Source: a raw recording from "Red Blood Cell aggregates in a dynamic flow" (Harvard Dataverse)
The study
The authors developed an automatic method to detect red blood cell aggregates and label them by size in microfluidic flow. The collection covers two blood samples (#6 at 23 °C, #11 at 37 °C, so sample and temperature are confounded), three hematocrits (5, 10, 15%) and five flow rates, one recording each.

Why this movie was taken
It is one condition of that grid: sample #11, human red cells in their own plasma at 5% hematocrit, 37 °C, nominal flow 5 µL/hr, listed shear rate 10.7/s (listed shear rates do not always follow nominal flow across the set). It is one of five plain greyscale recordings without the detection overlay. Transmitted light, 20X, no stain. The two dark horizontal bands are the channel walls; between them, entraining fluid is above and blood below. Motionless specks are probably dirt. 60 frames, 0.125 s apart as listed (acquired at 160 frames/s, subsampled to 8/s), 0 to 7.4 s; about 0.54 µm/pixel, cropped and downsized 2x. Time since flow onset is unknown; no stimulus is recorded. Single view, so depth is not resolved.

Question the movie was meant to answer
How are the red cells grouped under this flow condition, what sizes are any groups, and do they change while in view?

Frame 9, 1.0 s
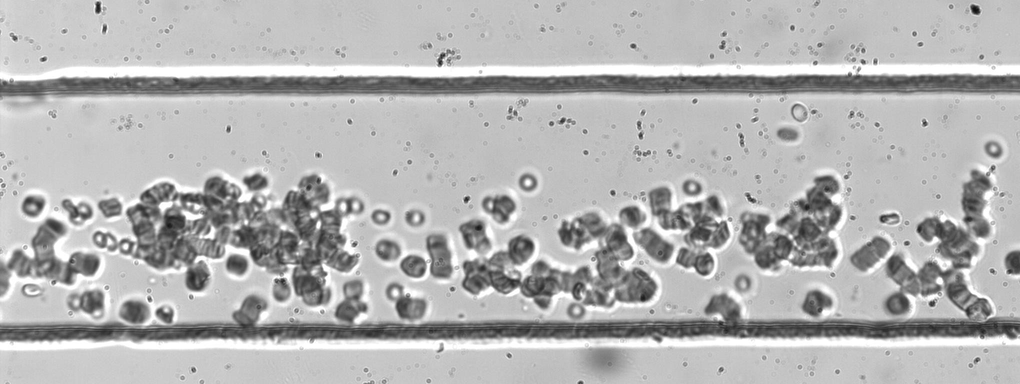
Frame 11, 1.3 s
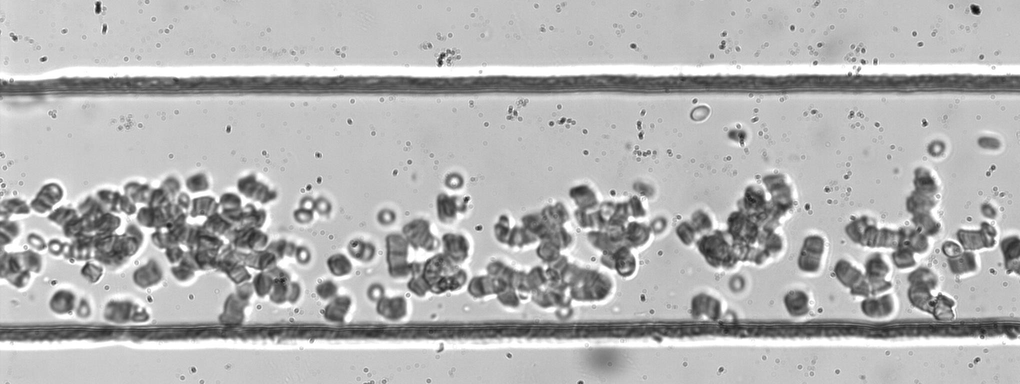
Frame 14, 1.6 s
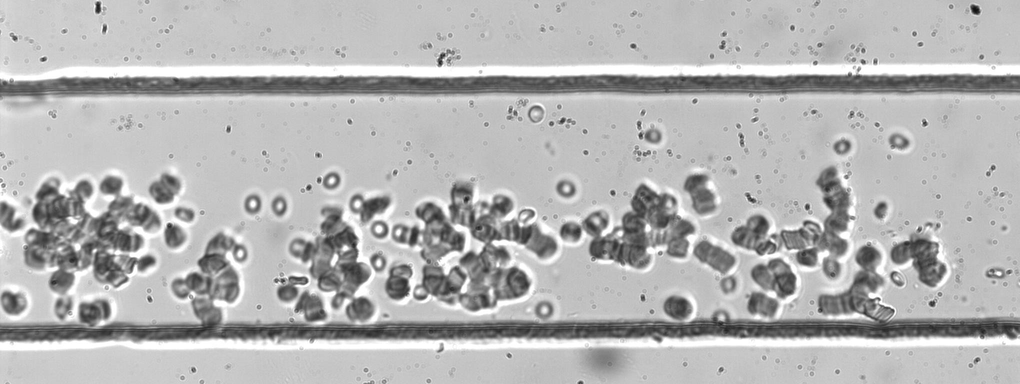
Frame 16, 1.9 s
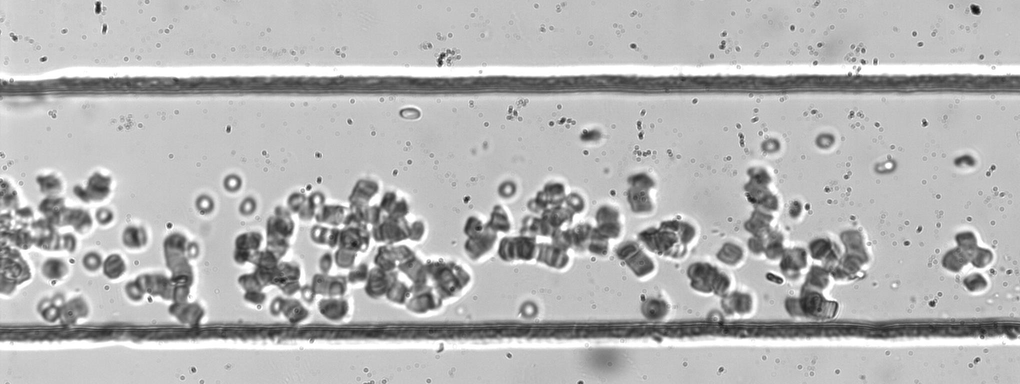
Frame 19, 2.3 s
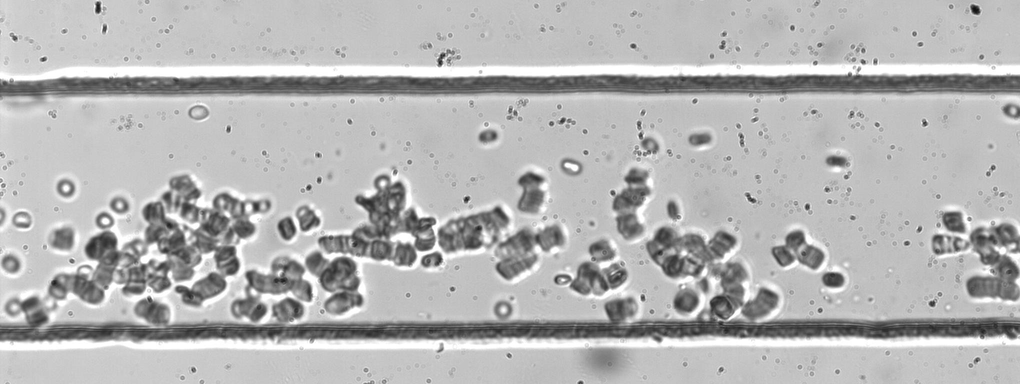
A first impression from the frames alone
A long rouleau stays nearly perpendicular to the flow for about 4 s, much longer than the shear inferred from single cells should allow. Seen: what looks like the same cross-banded rouleau can be followed sample to sample from about 1.0 to 5.0 s. It stays roughly upright even though it gains and loses neighbours at its foot. Known: a rod lying across a shear flow is at its fastest-turning orientation and turns at about the local in-plane shear rate. The 1-2/s average gradient estimated from single cells would swing it toward the flow within about a second. The notes' top and foot displacements (about 58 and 51 µm over a 75 µm span in half a second) imply only about 0.2/s. Inference: the rouleau sits in a nearly flat part of the in-plane profile, as expected if shear lies mainly through the depth, or its attached cells resist rotation. Either way, the listed 10.7/s would not be the rate this aggregate feels, which could explain why large groups survive. This goes beyond the notes, which treat the upright posture only in short intervals.

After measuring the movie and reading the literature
One upright red-cell stack seems to roll
One stack of red blood cells stayed crosswise to the flow for about four seconds because it travelled near mid-channel, where speed hardly changes across the channel, and its outline repeatedly turned into its own mirror image as if it were rolling about its long axis.

Not tested: shear through the depth, and the original 160 frames/s. The cause offered below is inference.

Red cells in plasma stack into rouleaux. Across an in-plane shear flow such a stack should swing toward the flow; the first reader noticed one that did not.

The observation holds for that one stack, visible in all 33 frames from 9 to 41. Its tilt wobbles between about -18 and +22 degrees and ends within 2 degrees of its start. At the wall-layer gradient the reader quoted, a rod would cross that range in half a second.

The main reason is ordinary. The stack straddles the channel midline, where the speed profile is nearly flat. Small objects give -0.37/s there, interval including zero, against -3.3/s in the lowest blood layer, though their bin medians scatter. The quoted 1-2/s average mixes these zones. Attached foot cells are not required: a free small stack alongside also stayed upright. Yet a flat profile is not the whole story: one Q10 stack stayed upright for a second on a sloped part of its profile, and one midline stack here lay along the flow.

The stack also seems to roll. With tilt removed, its outline resembles its mirror image after about five frames, itself after nine to ten, and itself again after seventeen to eighteen (period 9 frames, p=0.0015, optimistic). A transparent body turning about its long axis would do this. The cycle lengthened as flow slowed, 7.5 to 13.25 frames, each fit covering about one cycle. The small stack's rocking cycle covered 274-310 px each time, but its detilted mirror test gave 6.5 frames, not 10. So rolling is clear in one of two upright stacks here, with one similar stack in one of two testable other movies (Q7.5). Flexing, contact or shared disturbance could mimic it; the two stacks' wobbles are correlated (0.59).

If it rolls, shear through the depth of about 8-13/s would suffice, plausible for a 60 um deep channel. The reader was thus right about a flat in-plane profile, but the idea that the stack escapes about 10/s and therefore survives is not supported.

Automated turning rates follow Jeffery predictions only loosely. The flow is unsteady, although the group's paper describes constant shear. That paper reports areas and one shear rate per recording; no rouleau rotation appears in passages read. The linked 2017 paper was unavailable. Rolling of single red cells is known (PMC8767062); a rolling rouleau was not found in these searches.

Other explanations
1. Attached foot cells resist rotation: not required, since a smaller free stack was also upright (1 of 1 in this movie), but the foot may shape the wobble, e.g. +40 deg f20-33. Sole cause 0.1.
2. Succession of different stacks: excluded by frame-to-frame tracking; under 0.03.
3. Full in-plane tumbles between samples: half-turn 0.98 s at 10.7/s, 5.8 s at 1.8/s against 0.125 s sampling; under 0.03.
4. Wobble and mirror reversal from flexing, contact or passing aggregates, without rolling: not excluded; 0.3.
5. Slow flow only: unlikely, as the upright period includes the fastest interval, and a free stack lower down (y about 254) turned 115 deg in 0.6 s, f9-14.
6. Stack escapes the listed 10.7/s and so survives: right only for the in-plane direction at its height. If it rolls at half the shear, depth shear is about 8-13/s (inference); survival was not tested.

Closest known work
Nearest opened: PMC8767062 (passages): single red cells in shear of a viscous medium flip-flop with precession, then roll like a wheel with symmetry axis perpendicular to the shear plane. Same kind of motion; left as new is a possible example in one multi-cell rouleau in plasma.
PMC6053157 (opened, passages): same group and device; sizes and one shear rate per recording; no rouleau rotation in passages read.
PMC5355999 (opened, passages): large aggregates concentrate at channel centre where shear is lower; RBC orientation and rotation not resolved at its hematocrit.
PMC4065105 (opened, passages): aggregation and blunted profiles; no single-stack rotation seen.
PMC8113559 (opened, passages): simulated aggregation in pulsatile tube flow, low radial shear at centre; no rolling seen.
PMC7231304 (opened, passages): unsteady flow from syringe pumps at low rate, relevant to the speed swings.
PMC5554189 (not opened, abstract only): rouleau contact shapes. Jeffery orbits are established theory, no paper on them was opened.

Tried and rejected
Against or inconclusive:
Orientation rates against Jeffery predictions: correlation only 0.35, 0.11, 0.34 (main, Q7.5, Q10). In the main movie mean rates are +48 to +79 deg/s at y 250-315 and +4 at y 170-210, with SD 83-116; y 210-250 gave +33 against -1 predicted. Free stack at y 254 turned faster than predicted.
Midline stacks need not be upright: main f51-59, y 207 lay along the flow.
Small stack: raw mirror test clear (mirrored 0.81 at lags 4-5, self 0.82 at lag 10) but largely tilt; detilted effect small (0.068, period 6.5 frames, p=0.002).
Long-stack sub-windows fit 7.5 and 13.25 frames, so one 9-frame period is only an average.
Long and small stacks wobble with correlation 0.59 at 2-frame lag: shared flow disturbance could drive both; not separated.
First tilt trace locked onto a cell above the stack; replaced in a check.
Controls not significant: wall tumbler f38-48 p=0.11; flow-aligned Q10 stack amplitude 0.025, p=0.054.
Could processing make it? Median background, 2x downsizing and averaging cannot alternate mirror and self; the fixed bright right-hand halo lowers mirror scores at all lags. Detilting error, flexing seen in projection, and touching cells in the crop could contribute. Aliasing of a faster spin is unlikely given lag-1 similarity 0.86, but not tested at full rate.

